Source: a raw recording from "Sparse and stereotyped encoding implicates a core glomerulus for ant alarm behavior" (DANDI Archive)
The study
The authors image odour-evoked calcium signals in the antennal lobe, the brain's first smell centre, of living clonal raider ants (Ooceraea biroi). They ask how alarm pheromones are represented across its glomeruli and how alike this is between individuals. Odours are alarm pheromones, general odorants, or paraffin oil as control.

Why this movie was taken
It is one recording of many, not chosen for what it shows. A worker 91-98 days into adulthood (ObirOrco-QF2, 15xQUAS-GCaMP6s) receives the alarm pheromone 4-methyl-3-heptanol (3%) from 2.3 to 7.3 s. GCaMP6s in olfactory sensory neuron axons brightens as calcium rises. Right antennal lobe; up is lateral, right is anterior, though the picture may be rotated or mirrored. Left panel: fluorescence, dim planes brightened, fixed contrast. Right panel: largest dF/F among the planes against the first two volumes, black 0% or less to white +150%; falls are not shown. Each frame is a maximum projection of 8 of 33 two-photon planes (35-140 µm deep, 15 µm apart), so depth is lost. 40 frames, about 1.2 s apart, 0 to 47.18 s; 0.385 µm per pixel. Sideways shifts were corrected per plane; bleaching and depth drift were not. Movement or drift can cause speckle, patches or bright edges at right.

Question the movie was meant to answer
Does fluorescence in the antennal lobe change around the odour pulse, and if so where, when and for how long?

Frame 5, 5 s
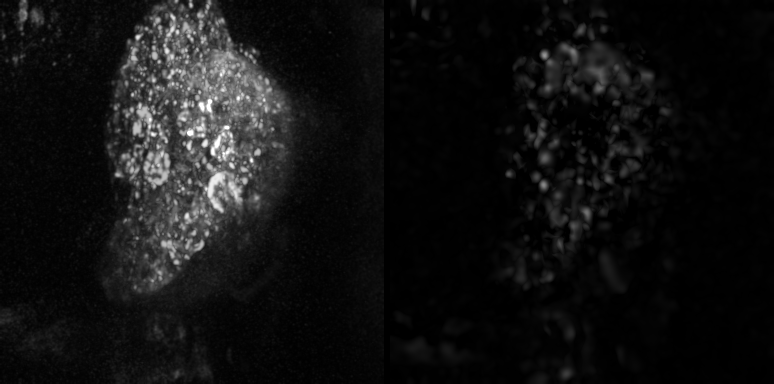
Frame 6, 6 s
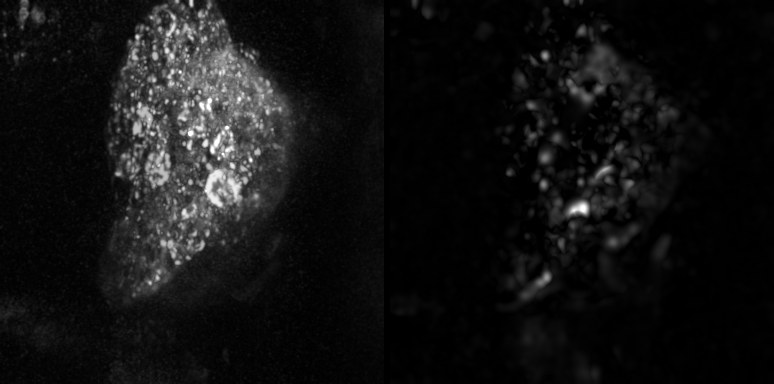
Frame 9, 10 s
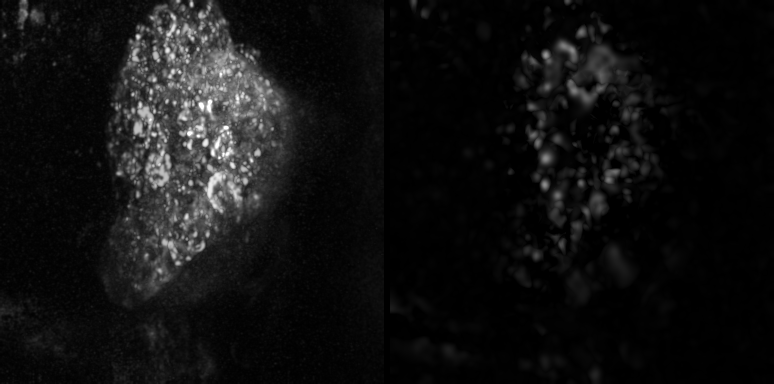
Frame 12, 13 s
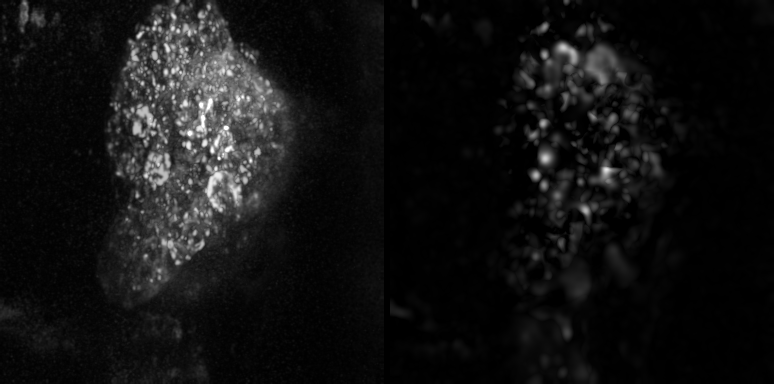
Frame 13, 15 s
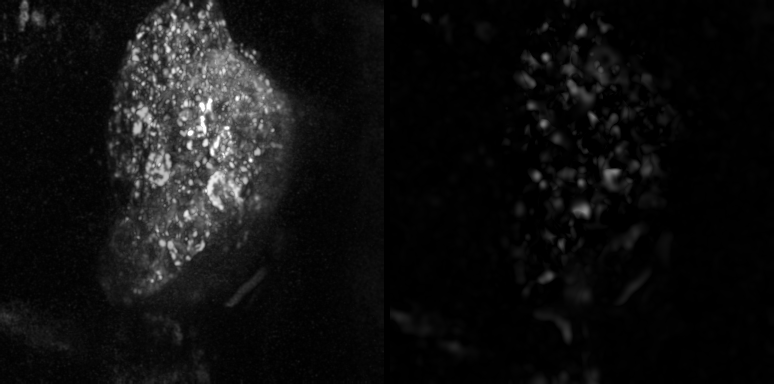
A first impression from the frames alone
One small territory rises late in the pheromone pulse, outlasts a change of brain position and fades smoothly. Seen: the patch appears at 6 s, is strongest at 7 to 8 s, is the clearest soft signal beside the ring at 10 s after the crescent has gone, and is nearly lost by 15 s. It stays dark at 18 s, although the ring and crescent look much as they did at 7 to 8 s. Most other bright territories swing on and off between volumes. Established: a slow rise and multi-second fall suits GCaMP6s, and alarm pheromones in this species engage few glomeruli. Inference: weak, delayed calcium entry into one glomerulus or part of one. The rise comes about 4 s after valve opening, which is late for sensory neurons unless odour delivery is slow. Drift or bleaching could also hide a later return, and the notes found no clear match in a second recording of this odour.

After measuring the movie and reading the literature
Small smell-centre spot brightens during ant alarm odour
In one of four recordings of this alarm odour, a spot about 8 micrometres wide in an ant's smell centre brightened by about a third near the end of the puff and faded within seconds, more than measured brain movement explains, but it was absent at the matched place when the same ant smelled the odour again, so that the odour caused it is unproven.

Two needed tests count against or are missing. The same ant's second trial of this odour does not show the event at the matched site (0 of 1), and no paraffin-oil recording or raw plane was available. The claim covers one event in one ant.

What is seen: a soft oval, 6-8 by 8-9 um, at the edge of a large axon ring. Its displayed dF/F is 10% at frame 5, 28% at frame 6, 37-26% over frames 7-10, then 14, 21 and 12%. It outlasts a change of brain position; the fade is only roughly smooth.

Could processing make it? The right panel is a maximum over eight planes against two baseline volumes taken in another brain position, and falls are hidden. So yes, in principle: the oval area already read 27% at frame 3, too early for odour, and the left panel shows little gain over baseline. I therefore compared frames with matching surrounding texture. Frame 7 matches 3 and 16 at r = 0.95, but local contrast is 26% against 5% and 2%; frame 9 matches 4 and 14 at about 0.9, with 28% against 9% and 3%. Four regressions leave 12-32 points at frames 7-10; one of them explains frame 6, so onset is insecure.

A lobe-wide null test then required excess over matched frames both before and after. The patch was the top site across 27 windows of its movie (14.1; best other site 7.9). In five other movies, 3 of 135 windows exceeded it, all in ketone recordings and all after the pulse; none of 81 windows did in the other three movies of this odour. The disc was sized on the patch, which favours it. A looser test without the shape term did not single it out at frames 7-11 and found larger late residuals.

An odour-evoked calcium rise in a small glomerulus or part of one is the best explanation, at about 50%. Local tilt at the ring edge remains at 30%, a spontaneous or airflow-related event at 16%. Failure to repeat might reflect moderate registration and planes 15 um apart, but this is untested.

Lateness is not established. Sites in the same ant's ketone recording also rise first at frames 6-7, and the record gives the trigger as 3 s. Delivery, sampling and indicator kinetics would suffice; this is inference.

Sparse responses to this alcohol are known from the same laboratory (PMC11265976), and variable time courses from another ant (PMC2841603). The source paper could not be opened. What is left is one unrepeated example of a known kind.

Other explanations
1. Local tilt or depth change at the ring edge plus drift (about 30%). For: ring shifts up to about 1.5 px; baseline position differs (frame 1 vs 3, r 0.60); patch abuts the ring; 27% raw dF/F at frame 3; looser state-matched residuals reach 39 points late. Against: frames 3, 7 and 16 are nearly the same position but only 7 has the oval; the bracketed test.
2. Spontaneous or airflow-related calcium event (about 16%). For: no repeat, no oil control, and in the ketone movies windows well after or just after the pulse score 14.5-31.3 (rec_15999921 frame 11, rec_15995796 frames 28-29), though these may be late odour responses or motion. Against: timing at the pulse.
3. Bleaching or display effect (about 4%). The right panel is a maximum over 8 planes and hides falls, so plane switching can reshape a patch; bleaching could hasten the fall or hide a later return but cannot make the rise. Patch values are far from saturation.

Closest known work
Nearest: PMC11265976 (opened). Same: species, indicator, lobe, odour, 5 s pulse, few responding glomeruli (PGb, PGa, G1-G4). Differs: 2-week and 2-month ants, glomerulus traces at 48%, three trials, single-plane regions. Left as new: only one unrepeated transient at 3% in an unidentified small territory.
PMC2841603 (opened): Camponotus fellah projection neurons; peaks from 200-400 ms to several hundred ms after the end of a 1 s odour, return over seconds. Same: timing varies by glomerulus. Differs: species, cell type, dye, odours.
PMC13733831 (abstract only available): spontaneous sensory-neuron calcium events in O. biroi pupae; not adults.
PMC9941220 (not opened, abstract in search): identifies the alarm pheromone.

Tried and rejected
Rejected: whole-brain depth cycling alone, since matched earlier and later frames lack the oval. Rejected: spill from the crescent, about 15 px away and dimmer at frame 9 (32 vs 55 display units). Rejected as repeats: spots in the same-odour repeat at 238,187 (inside the ring) and 272,158 (sustained to frame 23), about 30 and 72 px from the mapped site 226,214, where dF/F is 0-2% in the first 24 frames except one 8%. In the ketone movie the mapped site 225,217 flickers (26% at frame 5, 33% at frame 21) with no pulse-linked rise. Mapping is only moderate (r 0.47 and 0.35), so the site may be misplaced or lie between planes. Not accepted as a homologue: rec_16004673 spots at 236,171 and 245,194; rough mapping predicts 235,199, and the brighter spot returns at frames 23-28 and 39-40. No clear pulse-locked equivalent in rec_15992694 or rec_15999921. Positive check: the looser state-matched measure recovers visible transients in rec_16004673 (30 points, frames 9-13) and rec_15995796 (20.5, frames 7-11), but it also flags many off-pulse windows, so it is not specific.

